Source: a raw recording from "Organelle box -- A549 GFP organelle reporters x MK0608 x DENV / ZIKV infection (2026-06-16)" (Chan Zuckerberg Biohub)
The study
Live A549 human lung adenocarcinoma cells, each well carrying one GFP organelle marker and one mCherry virus reporter, are imaged with or without dengue or Zika virus, and with MK-0608 (an inhibitor of viral genome replication) or its solvent DMSO.

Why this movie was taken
It is one of 16 fields of well D6, Zika virus plus 30 µM MK-0608; companion wells are uninfected with DMSO (A6), uninfected with MK-0608 (B6) and Zika with DMSO (C6). Top left: GFP-tagged G3BP1, a stress granule marker (maximum projection, which may not span the whole cell depth). Top right: label-free phase, one plane. Bottom left: mCherry pAL17, a Zika translocation sensor; from general knowledge, such sensors sit in the endoplasmic reticulum and move into the nucleus when cut by the viral protease. Bottom right: merge, GFP green, mCherry magenta. Spinning-disk confocal, 0.353 µm per pixel. Four frames, at 0, 6, 12 and 18 h after the first; filming began a few hours after virus addition, dose not given. Cells can move, divide or detach unseen between frames. Gamma 0.7, fixed contrast; the brightest parts can saturate. No bleaching, drift or focus correction.

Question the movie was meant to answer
With virus and MK-0608 both present, do the distributions of G3BP1 and the sensor, or the cells themselves, change over 18 h, and how does this compare with the other wells?

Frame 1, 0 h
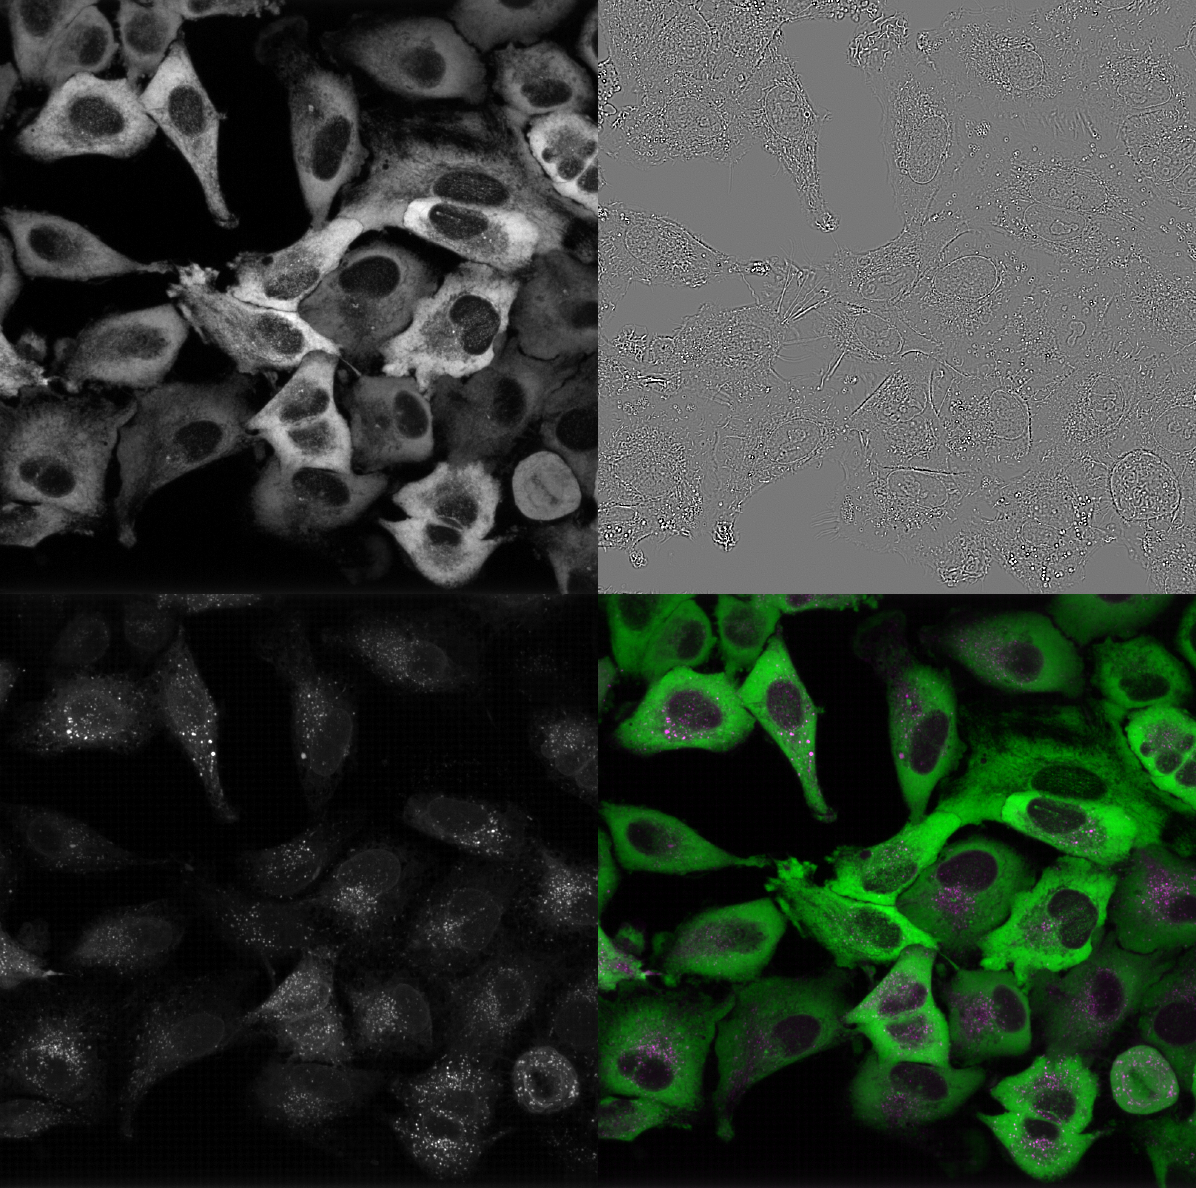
These A549 lung carcinoma cells report on two steps of Zika infection. G3BP1 is a cytosolic RNA-binding protein that condenses with untranslated mRNA into stress granules when translation initiation stalls, for example after double-stranded RNA activates PKR; Zika is known to counter this response. The pAL17 sensor should stay anchored at the ER until the viral NS2B-NS3 protease cuts it, freeing mCherry to enter the nucleus. MK-0608, a nucleoside analogue, blocks the viral polymerase, so incoming genomes could still be translated but not amplified, and too little protease should accumulate to move much sensor.

At this point the cells show neither response. G3BP1 is spread through the cytoplasm and largely excluded from nuclei, with only a few tiny specks in some cells and no large granules; its brightness differs between cells, probably through unequal expression. The sensor leaves nuclei dark, with faint nuclear rims in some cells fitting ER retention. Much of it lies in perinuclear puncta, perhaps lysosomes or aggregates, which are not evidence of cleavage. The cells are spread and attached, and one rounded cell is in mitosis, its chromosomes forming a bar that excludes G3BP1. This could reflect early infection, drug block or no infection; one frame cannot separate them.

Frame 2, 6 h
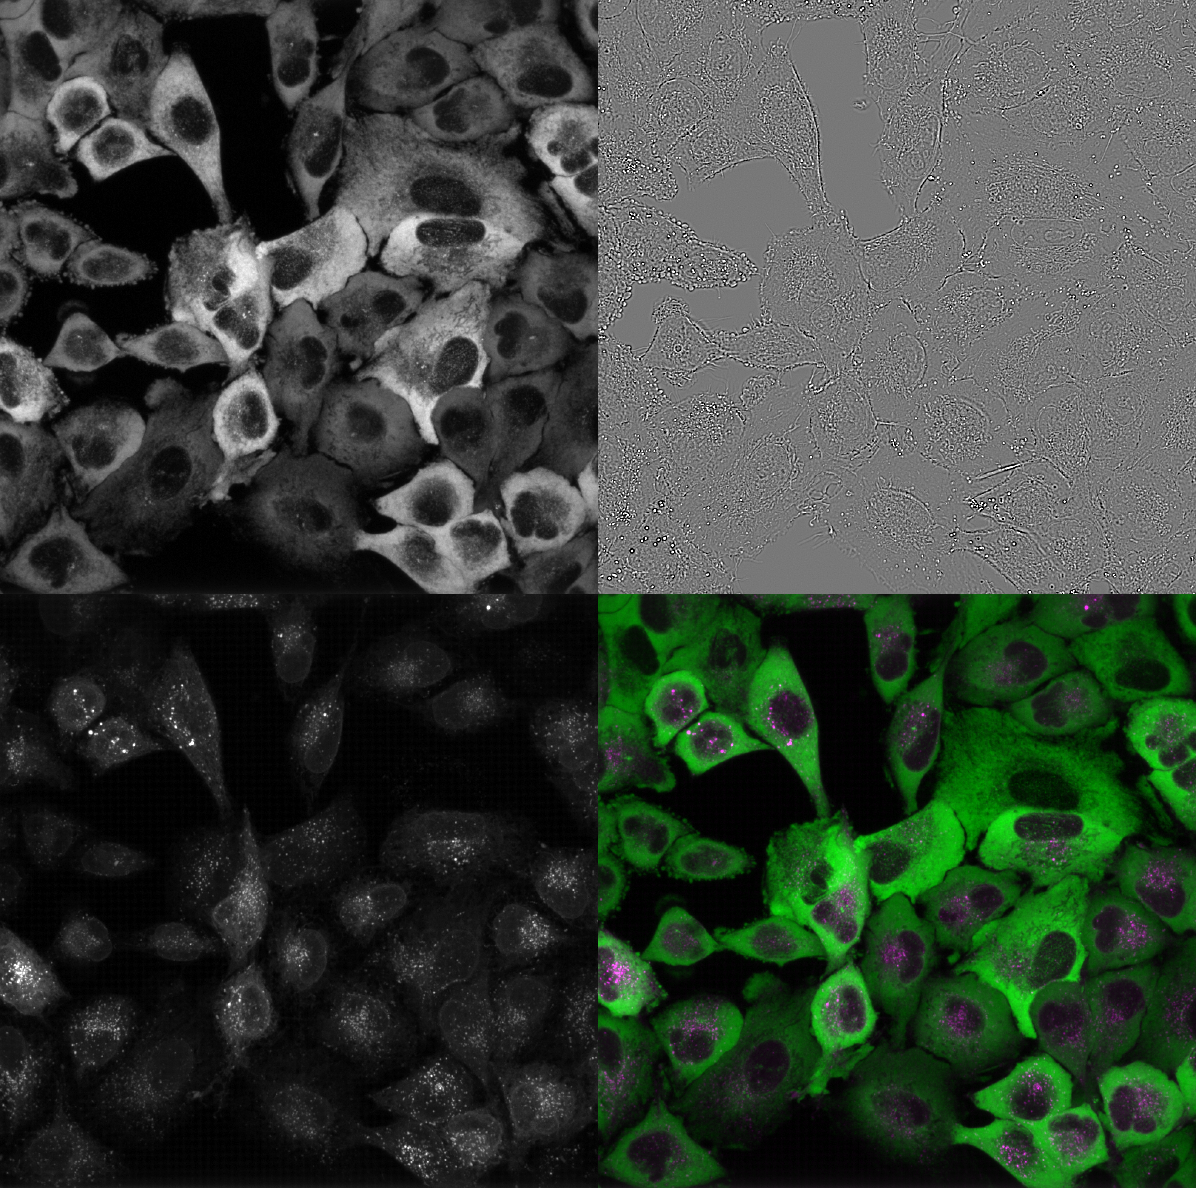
The cells keep cycling and moving, and neither reporter shows a clear antiviral or viral response. The rounded mitotic cell is gone, presumably divided, and several small, closely paired cells now stand where single larger ones were. The clearest is a pair near the upper left, where both cells carry unusually large sensor puncta like those of the single cell there before, so they are probably its daughters, having shared its puncta at division. Proliferation at this pace argues against marked drug toxicity or a virus-induced arrest so far.

G3BP1 remains diffuse and outside nuclei, with only the same sparse specks, so there is no sign of the widespread translation arrest that would assemble stress granules. The sensor still forms perinuclear puncta and faint nuclear rims. Weak haze over some nuclei could be ER above or below them and is not convincing cleavage. This fits MK-0608 keeping viral protease low, but also slow or absent infection; the untreated Zika well must decide.

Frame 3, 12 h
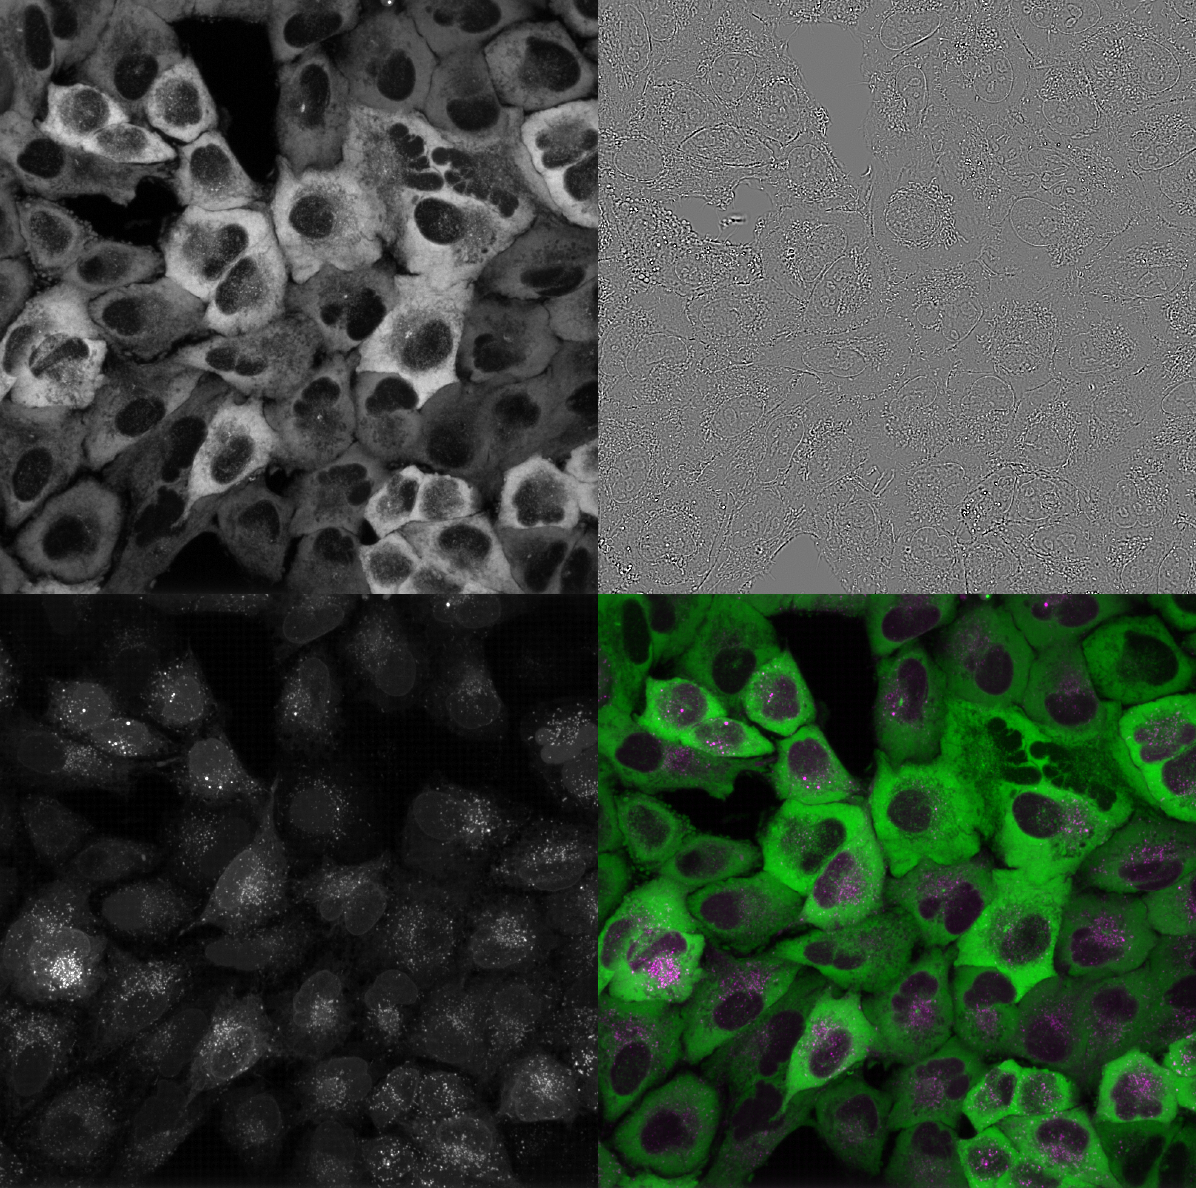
The sensor has begun to leave its ER anchor in a minority of cells. The upper-left pair with large sensor puncta and the two cells that replace their elongated neighbour now have nuclei evenly filled with mCherry, where at 6 h the sensor around these nuclei formed mainly rims and puncta. A few other nuclei, including lobed ones at the far right edge, are also filled and have lost their rim. Most nuclei still show only weak haze or outlines, much as in uninfected wells, so release is early and uneven. Viral protease is the likeliest cause, which would mean translation is under way despite MK-0608.

G3BP1 remains diffuse with only small specks, so these cells have not assembled granules along with the early sensor release.

The population keeps growing and closing its gaps. The pair replacing the elongated cell, and extra cells in the bright lower-right cluster, point to unseen divisions. The large, flat upper-right cell probably divided too. Its single oval nucleus is replaced by two facing clusters of G3BP1-excluding lobes with a faint seam between them, as expected if each daughter rebuilt envelopes around separated groups of chromosomes; vacuoles are possible without a DNA marker. Similar multilobed nuclei occur in uninfected wells with and without the drug, so this need not be viral.

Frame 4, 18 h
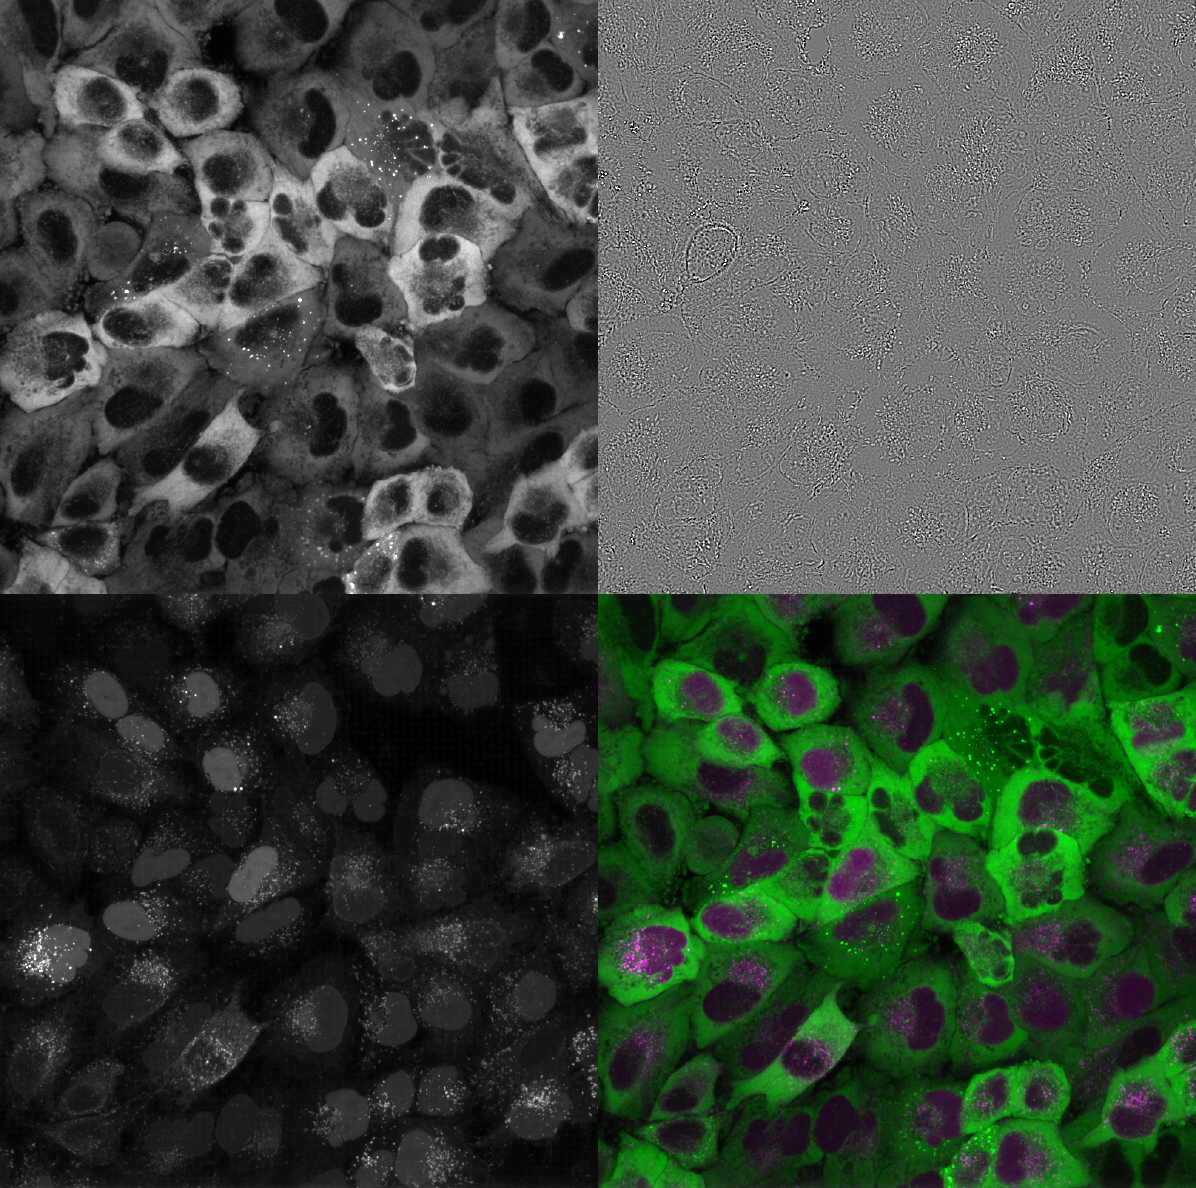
Sensor release strengthens and spreads, and a G3BP1 response joins it in part of the population. Many more nuclei are evenly filled with mCherry, and the upper-left cells that were among the first at 12 h have brightened by roughly 40 to 100%. Viral protease is the likeliest cause, so infection is progressing despite MK-0608. The drug alone is an unlikely cause, because sampled uninfected cells given MK-0608 keep the sensor mainly around their nuclei over the same 18 h.

About half a dozen cells have condensed G3BP1 into bright cytoplasmic granules, absent at 12 h. They could be stress granules after PKR senses double-stranded RNA and translation stalls. In A549 cells, however, double-stranded RNA commonly activates RNase L first and builds stress-granule-like RNase L bodies instead [PMC11234502]; this marker alone does not separate them. Several granule cells have sensor-filled nuclei, yet most sensor-positive cells lack granules. That fits other work in which only about 10% of Zika-infected Huh7 cells held stress granules [PMC6613768], or brief granules missed between frames.

The flat upper-right cell is now clearly two cells with lobed nuclei; one has granules and the other none, so probable sisters respond differently. More cells contain multiple G3BP1-excluding lobes, and sensor fills some, showing they are nuclear. One cell has shrunk, as if dying. Another has rounded and lost its G3BP1-excluding nucleus, perhaps in mitosis. Most remain attached.

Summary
Zika translation produces NS2B-NS3 protease, which should cut the ER-anchored sensor and free mCherry to enter nuclei. Replication also makes double-stranded RNA, which can stall translation and condense G3BP1 into granules. MK-0608 should limit both by blocking genome amplification.

At 0 and 6 h, G3BP1 was diffuse and cytoplasmic, while the sensor was perinuclear and punctate with faint nuclear rims. By 12 h a minority of nuclei, including those of the upper-left punctate cells, were evenly filled with sensor, with no granules yet. By 18 h many nuclei were filled, at very different intensities, and about half a dozen cells had bright G3BP1 granules. Sensor release therefore began between 6 and 12 h and spread by 18 h, ahead of visible granules. The cells kept dividing and had filled most gaps by 12 h; one large flat cell apparently became two cells with multilobed nuclei. At 18 h one cell had shrunk and another had rounded, perhaps to divide, but most stayed attached.

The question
Both distributions change, late and unevenly, while the cells proliferate without widespread death. Nuclei holding at least twice the surrounding sensor numbered 1 of 41, 2 of 49, 8 of 50 and 26 of 59 at 0, 6, 12 and 18 h, by an approximate automatic count. A second field of this well gave 8 of 57 at 12 h and 26 of 58 at 18 h, with granules also appearing only at 18 h.

In one Zika field without drug (C6), 29 of 62 nuclei were already filled at 12 h and 32 of 57 at 18 h. Granule-bearing cells were numerous from 12 h, and the brightest nuclei were brighter than here. In one uninfected DMSO field (A6) and two uninfected MK-0608 fields (B6), at most 2 nuclei per field met the criterion at 18 h, and no granule-filled cells appeared. Neither response is thus explained by the drug or by time in culture. MK-0608 most probably delays and weakens infection, by roughly one 6 h interval here, rather than stopping it. This rests on few fields from single wells, so well-to-well differences in infection are not excluded. Incomplete block is plausible, as reported half-effective concentrations against Zika are around 5 to 15 µM [PMC4862633], not far below the 30 µM used.

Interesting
The upper-left cells with large sensor puncta, probably partly siblings, were among the first to fill their nuclei. Infection before division may have passed to daughters, or high sensor expression may ease detection. Confidence is low to moderate; frequent imaging with lineage tracking, normalised to total mCherry, would test it.

The two probable sisters of the flat cell differ at 18 h: one has granules, the other none, with only slightly different diffuse G3BP1. Several other granule cells are dim, but depletion of the soluble pool is not established. Granules may be PKR-dependent stress granules or RNase L bodies, which A549 cells commonly form instead after double-stranded RNA [PMC11234502]. Imaging every few minutes in cells lacking PKR or RNase L would separate these.

Many nuclei at 18 h are indented or lobed, often with sensor puncta in the hollow. Lobed and multilobed nuclei are also present in uninfected wells with and without drug, so they are largely a feature of these cells and need not be viral. Missegregation in mitosis is a likely source; DNA and lamin staining with counts across all four wells would show whether infection adds to it.

